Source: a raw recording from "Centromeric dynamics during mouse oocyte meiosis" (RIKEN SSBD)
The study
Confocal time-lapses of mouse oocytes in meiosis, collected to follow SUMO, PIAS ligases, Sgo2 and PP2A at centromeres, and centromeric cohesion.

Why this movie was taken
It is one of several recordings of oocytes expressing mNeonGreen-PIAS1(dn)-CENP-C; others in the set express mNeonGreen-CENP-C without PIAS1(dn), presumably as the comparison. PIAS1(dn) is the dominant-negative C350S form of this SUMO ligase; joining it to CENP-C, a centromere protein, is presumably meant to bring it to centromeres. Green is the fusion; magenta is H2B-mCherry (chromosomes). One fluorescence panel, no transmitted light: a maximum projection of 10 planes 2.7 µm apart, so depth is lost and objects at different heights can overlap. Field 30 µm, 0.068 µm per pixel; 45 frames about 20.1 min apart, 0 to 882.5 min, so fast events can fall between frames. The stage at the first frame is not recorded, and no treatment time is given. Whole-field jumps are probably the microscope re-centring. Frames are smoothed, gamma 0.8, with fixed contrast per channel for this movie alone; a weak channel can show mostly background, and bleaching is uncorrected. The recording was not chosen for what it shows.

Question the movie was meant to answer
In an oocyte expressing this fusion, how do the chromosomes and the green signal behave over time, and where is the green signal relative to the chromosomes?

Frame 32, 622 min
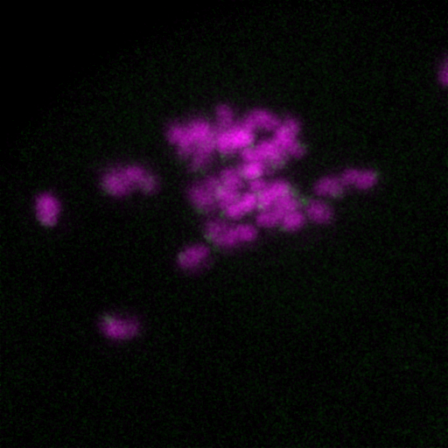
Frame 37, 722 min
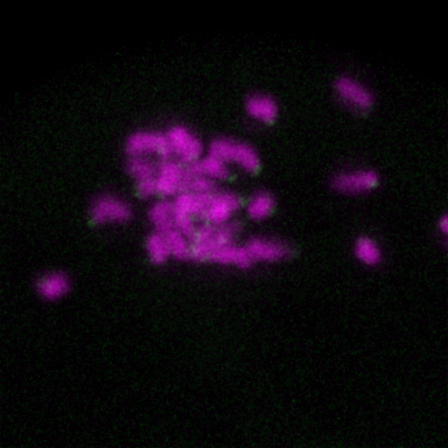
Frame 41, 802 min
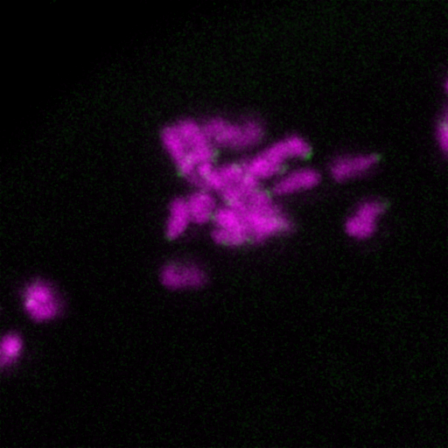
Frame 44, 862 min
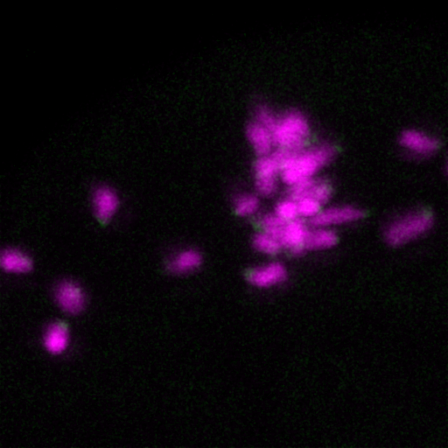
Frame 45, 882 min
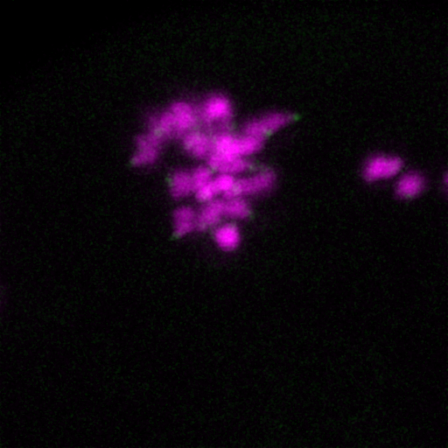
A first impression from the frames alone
Meiosis II chromosomes gather repeatedly but never hold a plate, and shed small, centromere-first bodies on opposite flanks. Seen: a band at 521 min, scattering from 542 min, bands again at 702 and 862 min, loose at 882 min, with no two daughter sets. Many outliers are about 2–3 µm long, carry at most one fusion focus and, by the earlier measurements, hold about 0.5–0.7 of an average dyad's H2B. Known: cohesin-depleted eggs scatter chromatids and realign them (PMC9858517). Inference: centromeric cohesion is lost before anaphase II, probably linked to PIAS1(dn) at centromeres. Two sibling oocytes with the fusion also scatter, while one with CENP-C alone stays compact. Small dyads attached to one pole, or damaged attachments, are the main rivals.

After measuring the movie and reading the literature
Half-sized chromosomes scatter in SUMO-ligase-blocked egg
In a mouse egg carrying a disabled SUMO ligase at its centromeres, chromosome pieces that are mostly about half the size of a normal second-division chromosome lie scattered on both sides of the main group for about five hours, which fits sister chromatids separating too early, as the study's own paper is reported to describe.

The decisive tests, chromosome spreads and centromere counts, cannot be run on these movies, so separation of sisters here is an inference from size.

What is seen: after the first division the oocyte keeps one chromosome set and never makes two daughter sets. In 16 of 16 frames from 562 to 862 min, 10-24% of the visible chromosome signal lies outside the main group, on both sides. In 47 of 55 sightings, an isolated body holds less than 0.45 of a bivalent's H2B in the same movie; the median is 0.32. L11 and L27, which carry the same fusion, give 26 of 27 and 32 of 41.

The controls mostly support a halving. In L7, with CENP-C alone, 19-21 objects have a median of 0.75 of a bivalent, and 5 of 99 fall below 0.45. L6 is less clean: its objects have medians of about 0.44-0.55, and 20 of 55 fall below 0.45, partly because its frames are cropped and include both sets. By share of visible chromatin the outliers are 3.0% against 5.0% for L7 dyads. The outliers are therefore about 0.4-0.6 of a dyad. Sightings repeat the same bodies and the fusion oocytes number three, so this is a consistent pattern, not a rate.

Much of the first reading must be narrowed. Bodies do not generally lead with centromeres: 21 of 43 point strongly outward here, but 14 of 20 point inward in L11. One focus is not diagnostic. The band-scatter cycle may be rotation in a maximum projection, since control L7's apparent thickness varies as much. In L11 the scatter largely resolves, with 0-9% outside the group at frames 40-45, and its most open frames give 23-25 objects, not 40. L14, a CENP-C movie, seems to remain in metaphase I and cannot serve as a control. Looseness is also normal for a time in L6 and L7.

Projection can hide or merge chromosomes, and it inflates an outlier's share of visible signal. It cannot create separate small bodies.

The best explanation is early loss of centromeric cohesion for at least some chromosomes (about 80%). Small dyads or faulty attachments could contribute. Cause is untested here: no wild-type-PIAS1 fusion movie is listed.

This is not new. A citing paper that I opened says Ding and colleagues in 2018, almost certainly the source, showed that SUMO and PIAS maintain pericentromeric cohesin after anaphase I. Scattering and rejoining of single chromatids after cohesin loss was filmed in PMC9858517. I could not read the source itself. I see nothing established here beyond those results.

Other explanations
(a) Small intact dyads pulled to one pole, about 12%. For: mouse chromosomes differ in size, small ones may stray more easily, and 20 of 55 control L6 objects are also below 0.45 of a bivalent. Against: only 5 of 99 in L7 and the high fractions in all three fusion oocytes. (b) Cohesion intact but attachments damaged, about 8%. It predicts full-size outliers with paired foci; only 3 of 55 sightings here are at 0.75 or more (9 of 60 with the looser filter), some clearly touching pairs. It can coexist with separation. (c) Overexpressed fusion rather than loss of PIAS activity: separation would still be real; cannot be excluded, because no wild-type-PIAS1 fusion movie is listed. (d) Phototoxicity or long culture, as sole cause, under 5%: L7, with the same name date and interval, orders its dyads. (e) Projection or rotation: can explain the band-scatter cycle and merges bodies in the main group, but not separate small bodies. (f) Anaphase II, about 2%: no two daughter sets.

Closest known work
Nearest paper opened: PMC9858517 (passages). Same: after partial Rec8 degradation in metaphase II mouse eggs, single chromatids scatter and many rejoin (about 62% realigned in 3 h). Different: cohesin removed directly, 5-min 3D imaging, no SUMO or PIAS. Nearest result: Ding et al. 2018 (not in the open library; known only through PMC12436617, opened in passages): by title and citation, the same pathway and the same conclusion. PMC12436617 itself reports single sisters when separase inhibition fails between the divisions: same outcome, different cause. PMC8629431 (opened in passages): dyad behaviour and cohesin cleavage; no SUMO passage returned. PMC5454377 and PMC3149067: search abstracts only. Left as new: nothing established.

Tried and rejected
Counting all chromatids in the main movie: overlaps. Dating the split: small objects appear in frames 22-26, but overlap and the polar body confuse it. Foci per body: no discrimination, and a low-threshold count found noise, up to 16 peaks on one body. Focus direction: opposite in L11. Plate formation from group thickness: confounded by rotation. L14 as a meiosis II control: bivalent-like ladder with foci on both flanks to the last frame and no halving. Simple peak counting gave 22-24 in L7 and 26-30 in L11, and only 20-30 in the main movie; replaced by watershed. The first L11 watershed count of 25-29 included other-set, edge and tiny objects; filtered, it is 23-25 at frames 34-36. Control L6 measured as a second size control: weaker contrast than L7. A check was a script error. L23 was not opened.

